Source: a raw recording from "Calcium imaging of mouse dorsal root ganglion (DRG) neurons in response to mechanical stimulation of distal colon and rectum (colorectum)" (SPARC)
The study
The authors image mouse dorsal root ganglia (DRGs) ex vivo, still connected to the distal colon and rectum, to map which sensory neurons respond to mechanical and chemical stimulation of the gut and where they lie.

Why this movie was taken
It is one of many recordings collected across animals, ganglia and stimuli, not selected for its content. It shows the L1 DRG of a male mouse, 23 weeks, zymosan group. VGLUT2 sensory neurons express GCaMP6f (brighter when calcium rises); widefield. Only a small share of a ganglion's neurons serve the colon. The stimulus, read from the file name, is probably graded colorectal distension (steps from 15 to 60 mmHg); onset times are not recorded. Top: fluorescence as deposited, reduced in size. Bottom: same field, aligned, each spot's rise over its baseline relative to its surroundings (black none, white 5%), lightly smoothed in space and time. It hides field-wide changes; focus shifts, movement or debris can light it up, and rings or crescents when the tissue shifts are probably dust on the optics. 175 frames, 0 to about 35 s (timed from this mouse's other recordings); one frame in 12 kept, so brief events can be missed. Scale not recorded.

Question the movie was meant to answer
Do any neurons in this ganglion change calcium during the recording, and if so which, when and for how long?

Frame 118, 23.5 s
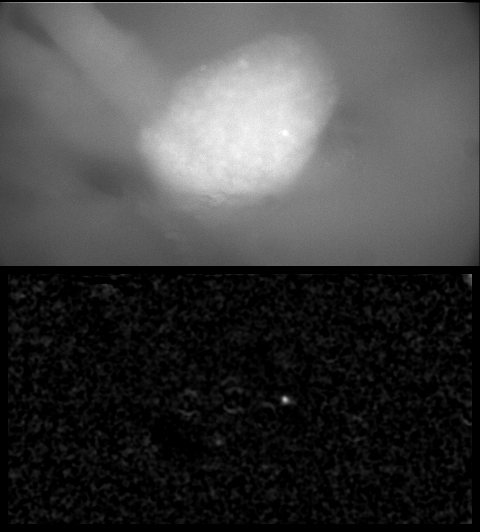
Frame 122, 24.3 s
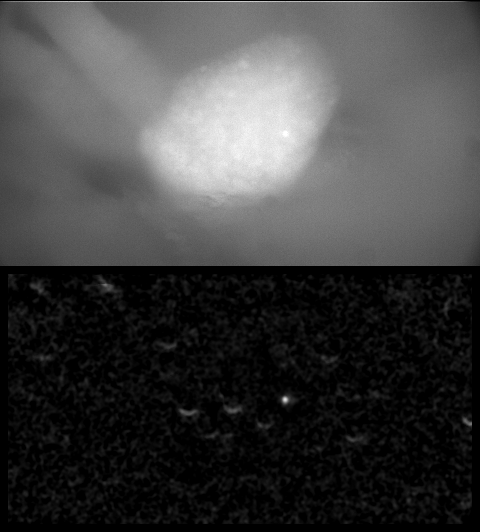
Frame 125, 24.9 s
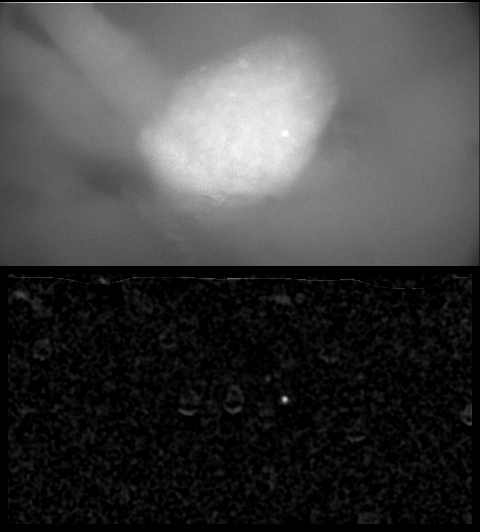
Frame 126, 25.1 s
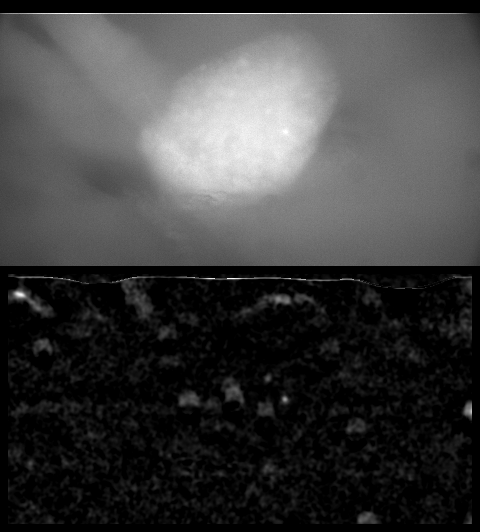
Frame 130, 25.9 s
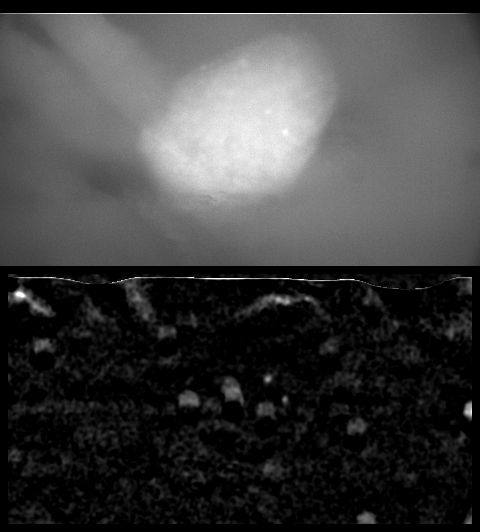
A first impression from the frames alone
A neuron fires a similar pair of bursts late in each of the two largest displacements, at nearly the same delay. Seen: the same spot brightens at about 21.5 and 22.7 s, then at about 28.0 and 29.6 s. Measured from the visible displacements (18.5 and about 25.0 s), the first burst comes about 3.0 s into both holds and the second about 4.2 and 4.6 s in. The cell is not evident during the two smaller displacements, and it clears around or soon after each return. Notes 9 and 14 record the late firing but not the repeated delay. Inference: this is the most stimulus-locked pattern in the movie. It fits a high-threshold afferent recruited slowly by sustained stretch, or one driven by something that builds up during the hold. Only two repeats exist, and a dust streak lies nearby, but the bursts begin in steady holds and the position repeats, which argues against a simple movement effect.

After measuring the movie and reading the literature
Neuron bursts favour strong stretch, timing unreliable
One cell in a mouse sensory ganglion truly fired a pair of bursts about three seconds into each of the two largest presumed gut stretches, but in three other recordings of the same cell the delay, the number of bursts and even the stretch step changed, so the matching delay is probably chance.

The decisive tests are missing: valve or pressure times, full-rate traces and proof that the cell serves the colon. What follows concerns one cell in one mouse.

The first reader saw a real neuron. In raw, motion-corrected fluorescence it brightens twice in each of the two largest displacements, peaking at 21.7 and 23.1 s, then 28.4 and 29.6 s. Hold times can be recovered because the deposited stack was already aligned and its black padding records the tissue shift: four holds of about 5 s, as in the published protocol. First bursts come 3.1 and 3.0 s into holds 3 and 4, and holds 1 and 2 are silent. Neighbouring points stay flat and three of four bursts map to one soma-sized spot. The 21.7 s burst, on which the equal delay depends, rests on the traces alone.

The fixed delay fails in 3 of 3 other distension recordings, where the same cell was found by registering resting images. In 4d it ignores step 3 and fires from 0.3 s into step 4. In 2d it starts 3.3 s into step 2, bursts through the gap, and fires from 0.4 s into step 4. In 7d it fires at the end of step 2 and after its release, then is silent in steps 3 and 4. It also fires before any step in 4d. Equal delays in 6d are therefore probably chance; two random delays agree within 0.2 s about 8% of the time.

A weaker claim survives. The cell is active in 5 of 8 largest holds and 2 of 8 smaller ones; 37% of frames in the largest holds against 8% elsewhere. A shift test, devised after seeing the data, gives p=0.006-0.007, survives every threshold tried and removal of the discovery movie (p=0.02-0.04), and is matched by 1 of 40 control spots at p<0.05. Against it, dropping 2d gives p=0.064, three of four movies do not reach 0.05 alone, and all four holds together give p=0.09. It is suggestive, not firm.

This fits a high-threshold afferent, a class this laboratory already describes, with some ongoing activity like that imaged in inflamed animals; chance clustering in a spontaneously active cell remains the main rival. Cause is untested: nothing here separates sensitisation by zymosan, drift between recordings or gut contraction. One kept frame in 12 limits timing to 0.2 s and may hide very brief bursts, but could not create these. The nearest paper opened is PMC7991386; in the passages read it does not report such timing, and its figures were unavailable. Only the irregularity of one cell is left as new.

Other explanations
1) Firing independent of distension, with chance clustering, likelihood about 0.25. For: 7d silent in both largest holds, activity before steps and after release, p=0.064 without 2d. Against: pooled p=0.006-0.007, robust to threshold. 2) Slow recruitment with a fixed delay of about 3 s (first reader's reading), likelihood about 0.05. For: 3.1 and 3.0 s in 6d. Against: in 4d nothing in step 3 and 0.3 s in step 4; in 2d 0.4 s in step 4 and already bursting before step 3 (nominal 0.1 s, not a true latency); none in 7d. Two random delays in a 4.9-s hold agree within 0.2 s about 8% of the time, and the pair was chosen after seeing it. 3) Something that builds up in the gut during the hold, such as contraction, likelihood about 0.05. No gut recording, so untestable here. The related 2019 preparation lists nifedipine, a smooth-muscle relaxant, in its dissection solution. 4) Dust, focus or motion artefact, likelihood about 0.02. Against: compact fixed spot in tissue coordinates, flat neighbours, on/off changes in steady holds; similar displacement in Lyr2_2d gives a slow shift of about -1%, not bursts. For: correlation with residual shift of 0.80/0.83 in 2d hold 4 and 0.61 (dx) in 6d hold 4, although both show compact spots. Sub-version of the best explanation, not separate: sensitivity drifts between recordings. For: strongest in the lowest-numbered file (7.8%), absent from the largest steps in the highest. Against: order is read only from names, and 4d (one of two largest holds) falls below the later-numbered 6d (two of two).

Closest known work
PMC7991386 (opened, passages), nearest: same lab, sensor and stepped distension, high-threshold afferents defined by pressure class. Left as new: only the repeat-to-repeat irregularity of one L1 cell, in a zymosan-group mouse. PMC6513768 (opened, passages): GCaMP6f recordings of 791 colorectal afferents, 18.2% of L6 afferents high-threshold; same stimulus and classes; differs in using L5-S1 ganglia and giving no burst delays in the passages read. PMC11017743 (opened, passages): spontaneous calcium transients in mouse L4 ganglion neurons in inflammatory pain, silenced by nerve block; same kind of ongoing activity; differs in being in vivo, hindlimb and GCaMP6s. PMC4983623 (search result only, not opened): reduced high-threshold colonic afferent mechanosensitivity in aged mice; not a timing study.

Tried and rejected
Dust or motion: rejected by event maps, neighbour traces and the Lyr2_2d control; residual-shift correlations in 6d are inconsistent (dy 0.47 then 0.03; dx 0.01 then 0.61), and 0.80/0.83 in 2d hold 4 goes against this rejection, but its map shows one compact 11% spot. Peak detector: it gave 0.2-0.9 peaks per random control spot per movie, and its onset times wander into noise, so I used consecutive active frames, local neighbours and maps. Shear 9.5 s peak (1.5%, neighbours to 1.4%): treated as noise, so shear silence is only to about that level. Hidden bursts in 7d holds 3-4: excursions at most 0.45% there. EXCERPTING: traces use every decoded frame, no projection. Maximum projections were used only to find the cell; other movies were matched by resting-image registration (correlation 0.87-0.95). Keeping 1 frame in 12 and reducing size cannot create a compact burst over several frames, but limits timing to about 0.2 s and could hide very brief bursts in silent holds. Tests not possible here: pressure or valve alignment, full-rate trace, proof of colorectal origin, saline-group comparison. Searches for delayed or bursting colorectal afferents found no direct match.

